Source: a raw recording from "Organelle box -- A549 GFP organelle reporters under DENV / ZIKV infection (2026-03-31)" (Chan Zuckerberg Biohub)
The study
Live A549 human lung adenocarcinoma cells, each well carrying one GFP-tagged organelle marker, were imaged in 3D every 6 h on a spinning-disk confocal in two uninfected wells, a dengue-virus well and a Zika-virus well.

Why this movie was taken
It is one of 9 fields of dengue well C2 with this marker, collected as part of a survey of organelles under infection; it was not chosen for what it shows. Left panel: GFP-TOMM20 (mitochondrial outer membrane), a maximum projection that may not span the cells' whole depth, shown with gamma 0.7 and fixed contrast; the brightest parts can saturate. Right panel: label-free phase of the same field, one plane. Scale 0.352 µm per pixel; no scale bar or clock is printed. Four frames, at 0, 6, 12 and 18 h after the first; filming began a few hours after virus was added, exact delay and dose not given. No channel reports which cells are infected. Cells can move, divide or detach unseen between frames. Bleaching, drift and focus were not corrected. Fields of one well may overlap and are not independent replicates.

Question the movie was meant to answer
In a dengue-infected well, do the mitochondrial marker's distribution and brightness, or the cells' number and shape, change over 18 h, and if so how?

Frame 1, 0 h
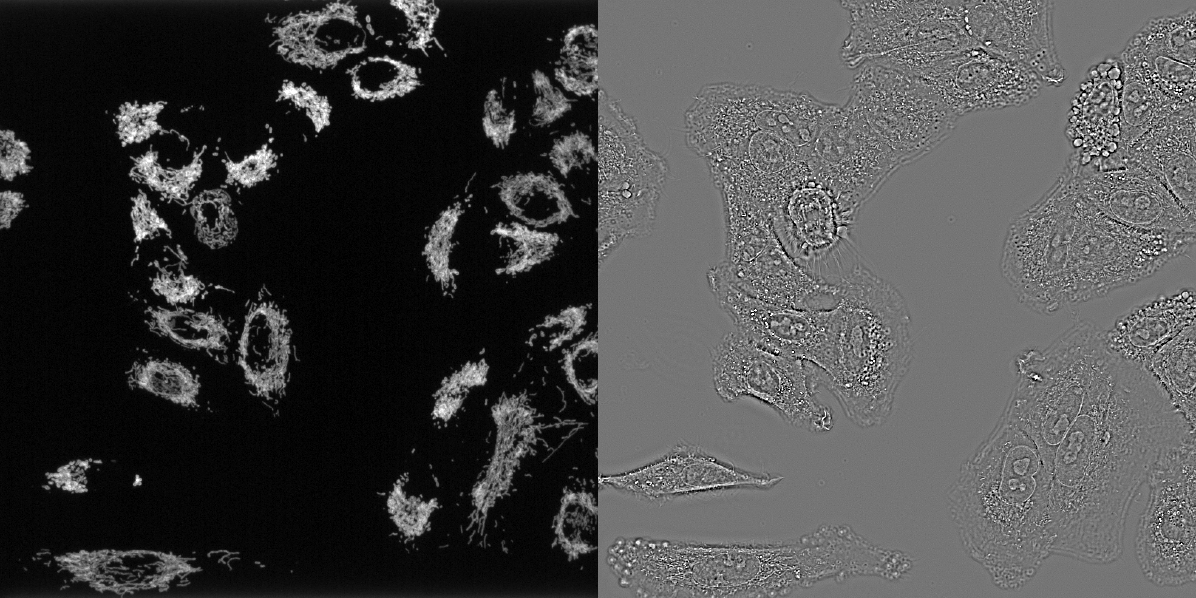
A549 cells are lung epithelial-derived cancer cells that grow as flat, adherent islands. GFP-TOMM20, part of the outer-membrane import machinery, outlines their mitochondria, whose layout depends on fission, fusion and transport along microtubules. Dengue virus replicates on remodelled ER membranes, which contact mitochondria. In other work, infection has been reported both to elongate mitochondria [PMC8540793] and, in A549 cells, to block their fusion by cleaving mitofusins [PMC4696832], so the network could shift either way, and infected cells may eventually round up or die.

At this first time point, a few hours after virus was added, most cells are well spread, with distinct nuclei and thin lamellar margins. Their mitochondria gather around the nucleus, as rings in some cells and one-sided caps in others, leaving the periphery sparsely populated. Some cells hold long separate tubules while others have dense, shorter-looking elements; this variety precedes any change we can measure and cannot be assigned to infection. One compact cell on the left island, with retraction-fibre-like projections, carries a dimmer, fine network around a dark centre; it may be entering or leaving division, or attaching weakly. Another, at the edge of the right-hand group, is covered in vesicle-like blebs, yet its mitochondria still form an orderly cap. Vesicle-covered edge cells also occur in uninfected wells of this experiment, so the blebs alone point to neither death nor infection. The population as a whole shows no obvious cytopathic effect yet.

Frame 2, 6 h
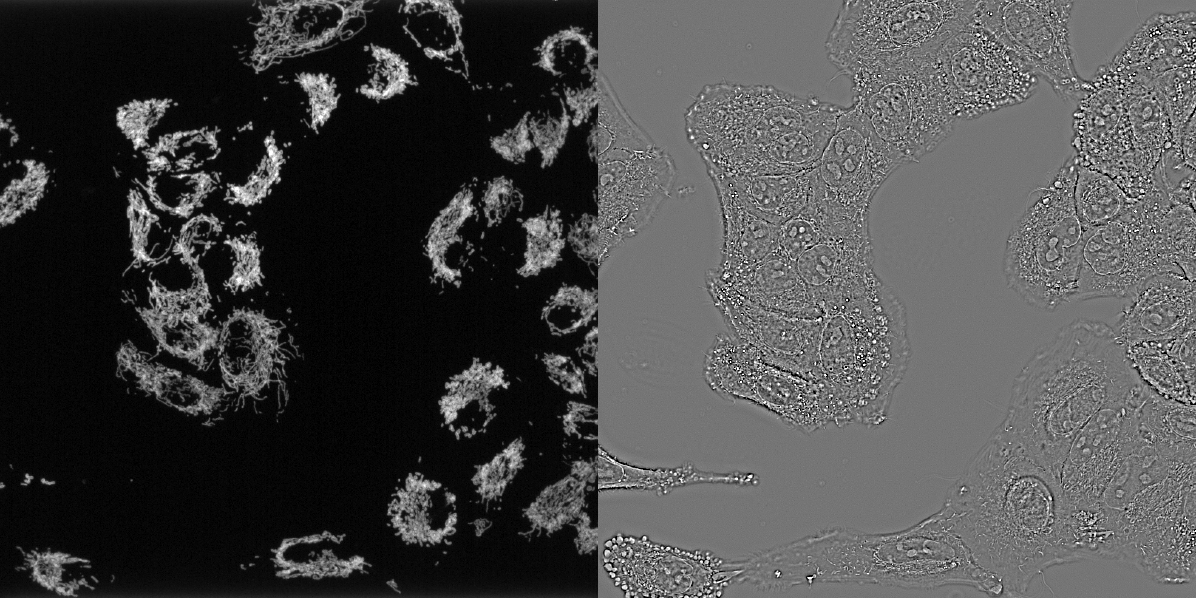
The population is still spreading, moving and dividing, with no sign of widespread dengue cytopathic effect. On the left island, the compact cell with retraction fibres has gone; two small, flat cells with separate nuclei and mitochondrial networks sit where it was. It was therefore probably rounding for division, though mitosis itself fell between frames. In the lower part of the right-hand group, a cell that had two clear nucleoli now has a domed, granular nucleus without them, ringed by its mitochondria, as expected when chromatin condenses in prophase. Where the blebbed cell stood, a flatter cell with a visible nucleus and an intact mitochondrial cap now carries vesicles at its free margin, so it probably respread rather than died.

Mitochondrial remodelling differs from cell to cell, and even in direction. At the island's lower right, a cell whose mitochondria closely ringed its nucleus now sends long, curved tubules outward. Fusion or reduced fission, together with microtubule-based transport, could produce this, and so could ordinary spreading. Conversely, in the lower right-hand group, a network of long parallel tubules about 56 µm end to end has been replaced by compact, dense masses roughly half that length, by contraction, division or both. TOMM20 brightness shows no clear common shift. Because infected cells are unmarked, neither change can be credited to dengue. At the bottom, two cells now lie where one elongated cell was, through division or migration.

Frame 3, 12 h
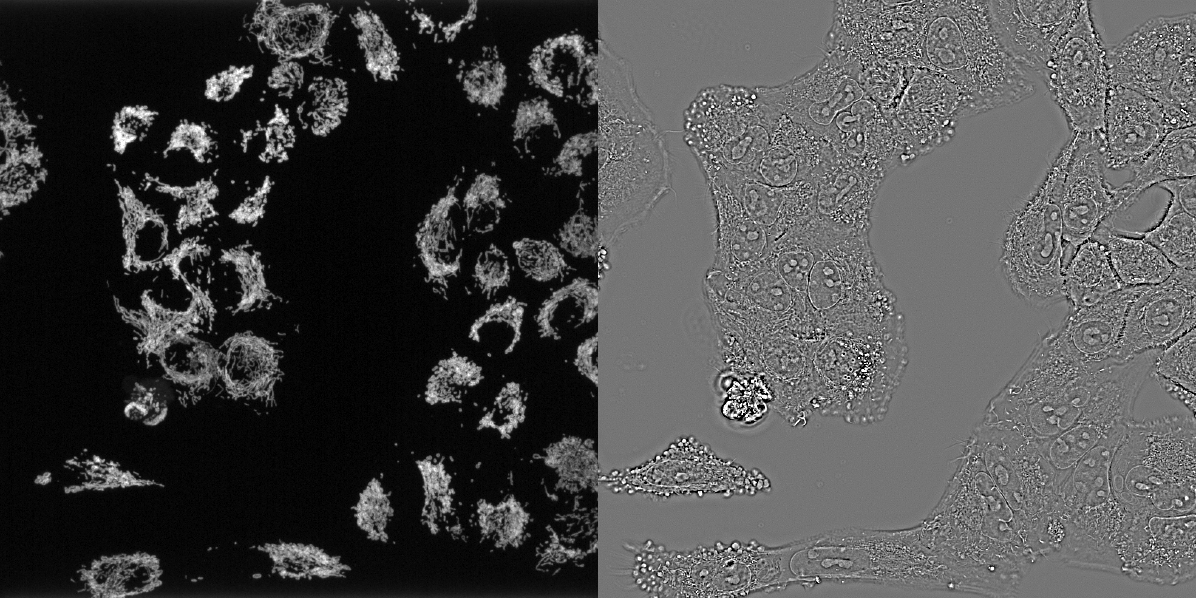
One cell on the left island now appears to be dying, while the rest of the population keeps dividing and moving. At the island's lower-left corner, where a flat cell with an extended mitochondrial network lay at 6 h, there is a tight cluster of blebs; its TOMM20 signal has collapsed into bright clumps within a faint haze. Apoptosis is the likeliest reading, with actomyosin contraction driving the blebbing, but necrosis remains possible. Dengue could be the cause, as could ordinary culture death.

Division explains at least part of the crowding. Where the prophase-like cell lay in the lower right-hand group, two nuclei now abut, each with its mitochondria on the outer side, as expected of sister cells. In the island's upper arm, a fresh cleft separates two compact cells whose mitochondria are short, separate and spread evenly, probably another pair just after cytokinesis. In the middle of the right-hand group, small compact cells border a newly opened gap, probably from recent division or retraction. Many mitochondria in the lower part of this group remain short and dense, as they already were at 6 h. The island cell that had sent out long tubules now holds them closer around its nucleus, their reach falling from about 20 to 13 µm from the network's centre. That extension was therefore at least partly reversible and gives little support to sustained virus-driven elongation. Among surviving cells, TOMM20 brightness shows no clear common shift.

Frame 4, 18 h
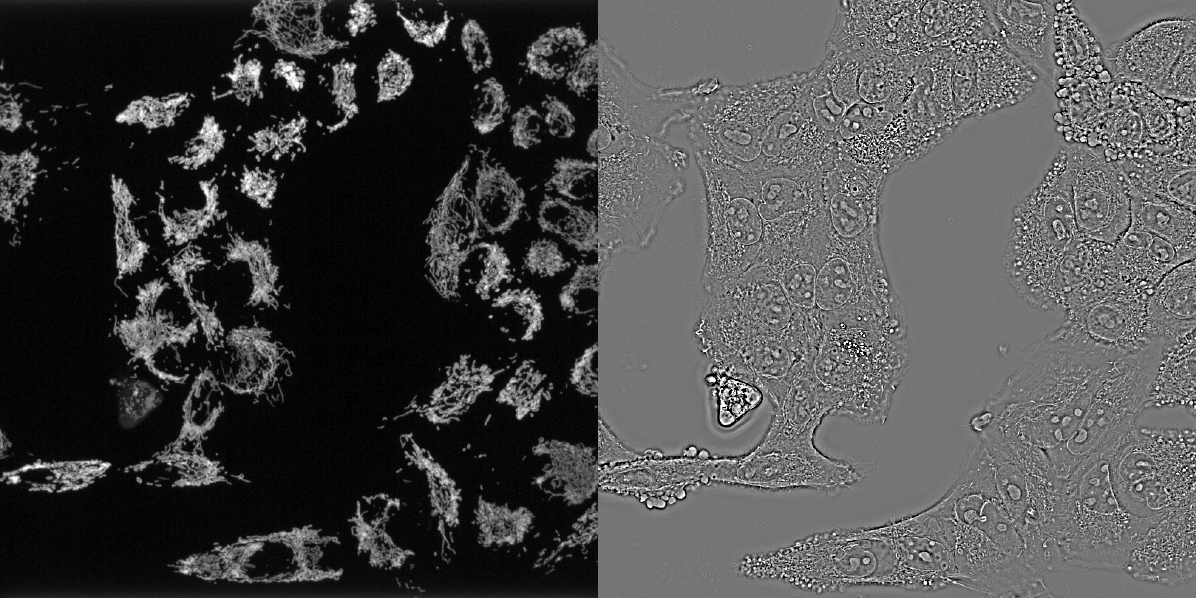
The dying cell at the island's lower-left corner has finished collapsing. It is now a compact, angular remnant whose bright TOMM20 clumps have broken up into dim, scattered specks within a faint haze, with about a third less signal than at 12 h. This fits mitochondria that have fragmented and are breaking down, although some of the haze may be autofluorescence. It supports death but not its cause.

The surviving cells keep rearranging. Below the island, a spread cell now bridges to an elongated neighbour, while the bottom cells have drawn in toward the right-hand group; which cell moved where is uncertain. The gap within the right-hand group has closed as its cells respread, and the edge cell there now holds long, loosely parallel tubules. At the island's lower right, the cell that had pulled its mitochondria in sends curved tubules part of the way out again, so its layout fluctuates rather than shifting steadily. Large blebs or vesicles again line cells at the upper edge of the right-hand group, as they did at 0 and 6 h. Their mitochondria remain structured, and just behind them two small neighbouring cells with facing mitochondrial crescents look like recent daughters, so this is not a dying cluster.

Over 18 h, network shape shows no clear population-wide shift. TOMM20 signal per mitochondrial area falls by roughly 7%, against 1–2% in three uninfected fields; focus, projection depth and crowding could account for so small a difference. Delayed or limited infection could explain the weak response.

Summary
A549 cells form islands whose shapes change as cells spread, migrate and divide. Fission, fusion and microtubule transport continually rearrange their mitochondria, outlined here by TOMM20. At 0 h, most cells kept mitochondria in rings or caps around the nucleus, with both long tubules and short, dense elements among neighbours. By 6 h, two flat cells replaced a compact cell on the left island, probably after division. Another cell, in the lower right-hand group, looked like prophase at 6 h and was replaced by an abutting pair of nuclei at 12 h, when the island's upper arm also held a probable sister pair. A cell at the island's lower right extended long tubules by 6 h; what is probably the same cell drew them in at 12 h and partly extended them again at 18 h. In the lower right-hand group the opposite happened: a long, parallel network at 0 h gave way to compact masses by 6 h. Between 6 and 12 h, one cell at the island's lower-left corner began dying: it blebbed and its TOMM20 collapsed into clumps, leaving a remnant with dim specks at 18 h. Division, perhaps with immigration, made the field more crowded. In other work dengue remodels ER and can alter mitochondria, but here infected cells cannot be identified.

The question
The movie answers this partly. Between 0 and 18 h, the number of cells in the field rose by roughly half (about 36 to 53 mitochondrial masses by an approximate automated count), and cells spread from about 61% to 71% of the field. Surviving cells stayed mostly flat and attached, though individual shapes changed considerably. Cell number also rose in the uninfected fields. TOMM20 distribution varied between cells and over time, without a clear shared move toward fragmentation, elongation or perinuclear collapse. TOMM20 signal per mitochondrial area fell by about 7%. It fell by 1–2% in three uninfected fields and, in two other fields of this dengue well, by a few percent in one and about 15% in the other. That is suggestive at most: only one dengue well was compared, its fields are not independent, and focus, crowding, saturation and projection depth were not controlled. The exception among cells is the dying one, at 12 and 18 h. The frames cannot show whether dengue caused any change, because infection is unmarked. The window may also be early: in A549 cells given a high dose of dengue, defective mitochondrial fusion was demonstrated at 24 h or later [PMC4696832].

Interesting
1. Large surface blebs or vesicles line cells at free margins in all four frames, often while their mitochondria stay structured, and also in uninfected wells. The cell covered in blebs at 0 h appears flatter, with an intact network, by 6 h. This could be reversible cortical activity rather than death or infection. The pattern is clear; reversibility rests on matching cells 6 h apart. Minute-scale imaging with a membrane dye and a caspase reporter, with and without virus or illumination, would test it.

2. Long, aligned networks appear in some spread or elongated cells, including the right-hand group's edge cell and the bridging cell below the island at 18 h. Cell spreading may stretch mitochondria along microtubules. My confidence is low to moderate, since compact networks also occur in flat cells. Micropatterned cells and microtubule disruption could test this.

3. The dead cell's remnant stays beside the island for at least 6 h while its TOMM20 signal fades by about a third. Neighbours may clear corpses slowly. Persistence is clear, but its cause is unknown. Annexin V, a membrane-integrity dye and viral-antigen staining would distinguish the possibilities.

